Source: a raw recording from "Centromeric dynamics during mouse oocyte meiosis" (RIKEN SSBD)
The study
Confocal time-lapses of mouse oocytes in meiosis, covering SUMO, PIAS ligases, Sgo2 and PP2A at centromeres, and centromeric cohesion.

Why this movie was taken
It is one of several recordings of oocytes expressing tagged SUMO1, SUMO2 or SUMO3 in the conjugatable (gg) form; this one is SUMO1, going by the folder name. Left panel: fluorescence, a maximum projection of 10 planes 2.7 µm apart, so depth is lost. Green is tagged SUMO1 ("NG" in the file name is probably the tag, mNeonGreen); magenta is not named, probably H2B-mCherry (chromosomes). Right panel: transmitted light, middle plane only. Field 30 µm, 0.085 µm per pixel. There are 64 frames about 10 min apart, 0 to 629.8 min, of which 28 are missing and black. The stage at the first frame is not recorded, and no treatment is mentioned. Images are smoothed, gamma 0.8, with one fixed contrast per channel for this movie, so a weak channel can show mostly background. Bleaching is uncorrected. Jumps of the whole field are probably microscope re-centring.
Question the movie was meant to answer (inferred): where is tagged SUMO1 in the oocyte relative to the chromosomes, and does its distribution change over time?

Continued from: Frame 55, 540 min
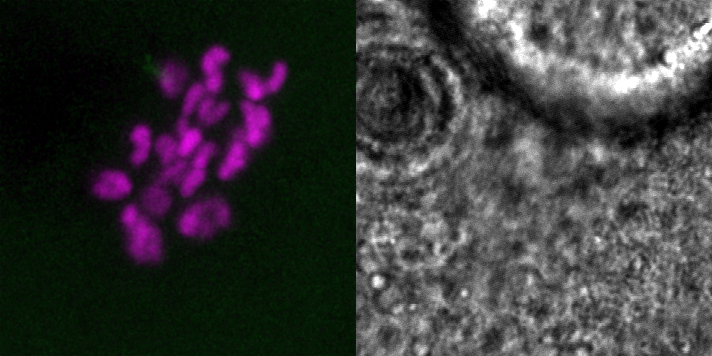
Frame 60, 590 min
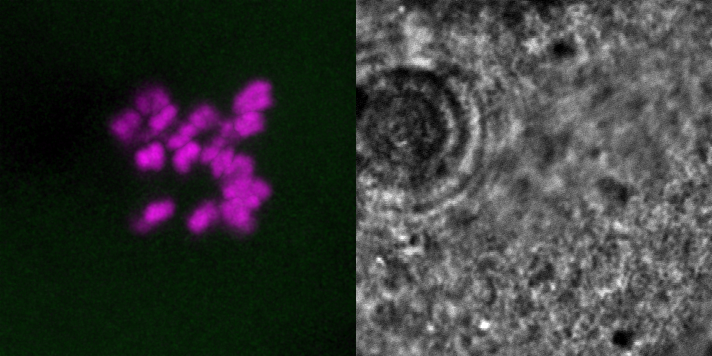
The oocyte is gathering its condensed chromosomes again, probably through meiosis II congression. The array was still about 20 µm long at 550 min but spans only about 13-14 µm by 590 min, so its earlier spread was not lasting elongation. Many bodies are now short, two-lobed and roughly parallel, consistent with dyads being oriented by spindle forces. One crowded side, an open gap and two separate bodies argue against a finished metaphase II plate, although a change of viewing angle could contribute. No sister separation is evident.

At 550 min SUMO1 marked a bright, curved rod about 6 µm long, one end touching the dim chromosome it neighboured before. It ran along the polar body boundary rather than clearly across it. A central-spindle or midbody remnant remains possible, but the rod was much larger and brighter than at 540 min, and in a sister oocyte with the same reporter a SUMO1 structure at this junction enlarged over about 70 min. SUMO1 material accumulating there, on a remnant or as an aggregate, is therefore at least as likely. By 590 min both rod and boundary are out of view, so movement of the oocyte may explain the loss as well as disassembly. SUMO1 still forms no repeated centromeric pattern.

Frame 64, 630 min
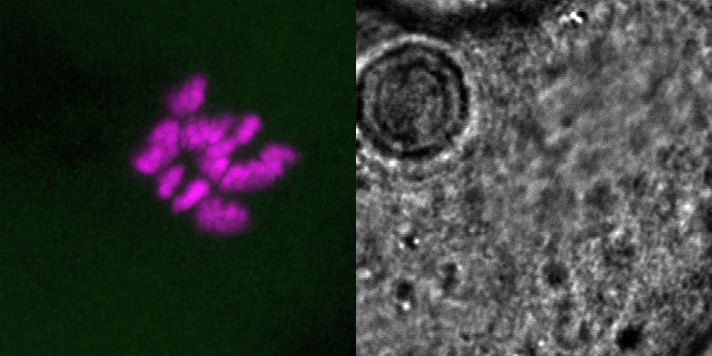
The oocyte is still congressing its meiosis II chromosomes, and alignment is not yet stable. By 610 min most had gathered into a slanting band about 14 µm long and 4-7 µm wide, with many long axes across it. This resembles a forming metaphase II plate in side view, with sister kinetochores pulled toward opposite poles. One two-lobed body, probably a dyad, lay apart but rejoined the edge by 620 min. The band then widened, and by 630 min it spans about 13-14 µm both ways with gaps reopened. Uncorrected attachments and chromosome oscillation could explain this, as could a tilting spindle.

Many bodies keep a common direction, matched by faint streaks in the smoother cytoplasm beside them, which probably marks an unlabelled spindle. No sister separation is visible, and the recording ends before stable metaphase II alignment. Diffuse SUMO1 has kept rising, to about three times its 470 min level in displayed brightness, but it is nearly equal over chromosomes and cytoplasm and forms no spots. The oocyte therefore shows no repeated centromeric accumulation at this contrast, though weak pools could be missed against this brighter background.

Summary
The oocyte leaves prophase arrest, divides its homologues and proceeds to meiosis II without rebuilding a nucleus. At 0 min, SUMO1 fills and outlines an intact nucleus. By 20 min the envelope has broken down, presumably driven by Cdk1, the chromosomes are condensing, and the remaining SUMO1 is mostly on chromatin; by 40 min it has left. Bivalents spread into a ring by about 130 min, probably around an unlabelled spindle, then shift back and forth. By 340 min 20 bivalents form a disc inside a round zone of diffuse SUMO1, probably a metaphase I plate seen end-on. From 390 to 410 min that zone becomes oval and the bivalents crowd along one direction, probably as the spindle tilts. Homologues separate between 430 and 450 min, presumably as separase cleaves arm cohesin. A polar body boundary appears at 460 min, and the retained chromosomes compact into a ring by 470 min. They scatter by 530 min, still condensed, then partly gather by 610 min, but no stable metaphase II plate is seen by 630 min. SUMO1 appears in peripheral bodies from about 130 to 270 min and near the polar body boundary at 490 and 540-550 min, while its diffuse signal rises from 470 min on.

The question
The movie answers this partly. SUMO1 distribution clearly changes: a bright nuclear pool, rim and folded mass, raised over several chromatin clumps (0 min); patches over most of the condensing chromatin (20 min); one body beside a bivalent (40 min) and a faint outline of the former nuclear territory (60-80 min); then clumps and rounded bodies mainly outside the bivalents (130-220 min), with one left at 270 min and none by 320 min. A faint haze fills the probable spindle region (clearest 270-410 min), no stronger on chromosomes than between them. A rod-like structure later lies near the polar body boundary (490, 540, 550 min). After 20 min, overlaps with bivalents were few and inconsistent. No repeated centromeric pattern appears. In an oocyte of the same dataset expressing SUMO2, the same measurement finds about 24-32 patches, nearly all on the chromosomes, through much of its later meiosis I, in line with reports of SUMO2/3 at centromeres and SUMO1 on spindles (PMC4616058). This supports a real difference, but contrast is set separately for each movie, so weak centromeric SUMO1 is not excluded: depth is lost, centromeres are unlabelled and bleaching is uncorrected. Free and conjugated SUMO1 cannot be distinguished.

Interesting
1. SUMO1 goes from a nuclear-sized outline to strands and clumps, then rounded, often pale-centred bodies that become fewer before disappearing (60-320 min). They could be nuclear pore or membrane remnants, or protein condensates; in other cells SUMO1-RanGAP1 sits on pore-bearing membrane stacks, the annulate lamellae (PMC4671610). Their presence is certain, their identity and fusion are not. Co-imaging a nucleoporin, RanGAP1 and a membrane dye at faster intervals, with a non-conjugatable SUMO1 control, would test this.

2. A SUMO1 structure near the polar body boundary appears, vanishes and returns as a rod about 6 µm long. Three other SUMO1 oocytes of the dataset also show bright SUMO1 structures near the polar body, and in one it enlarged over about 70 min. It could be a midbody remnant that gathers SUMO1, or an aggregate. I am confident of the signal but not of its identity. Tubulin or MKLP1 labelling in full-depth stacks, with and without SUMO E1 inhibition, would test it.

3. Diffuse SUMO1 in the cytoplasm is lowest around 340-390 min and then rises, about threefold in displayed brightness from 470 to 630 min, opposite to bleaching. Two of three other SUMO1 oocytes show a similar late rise. I am confident of the rise but not its cause: continued reporter synthesis, a growing free pool or a change of depth. The diffuse zone around the metaphase chromosomes could be spindle-bound SUMO1 or a free pool in an organelle-poor space. A non-conjugatable SUMO1, a spindle marker and whole-oocyte quantification against translation-blocked controls would separate these.

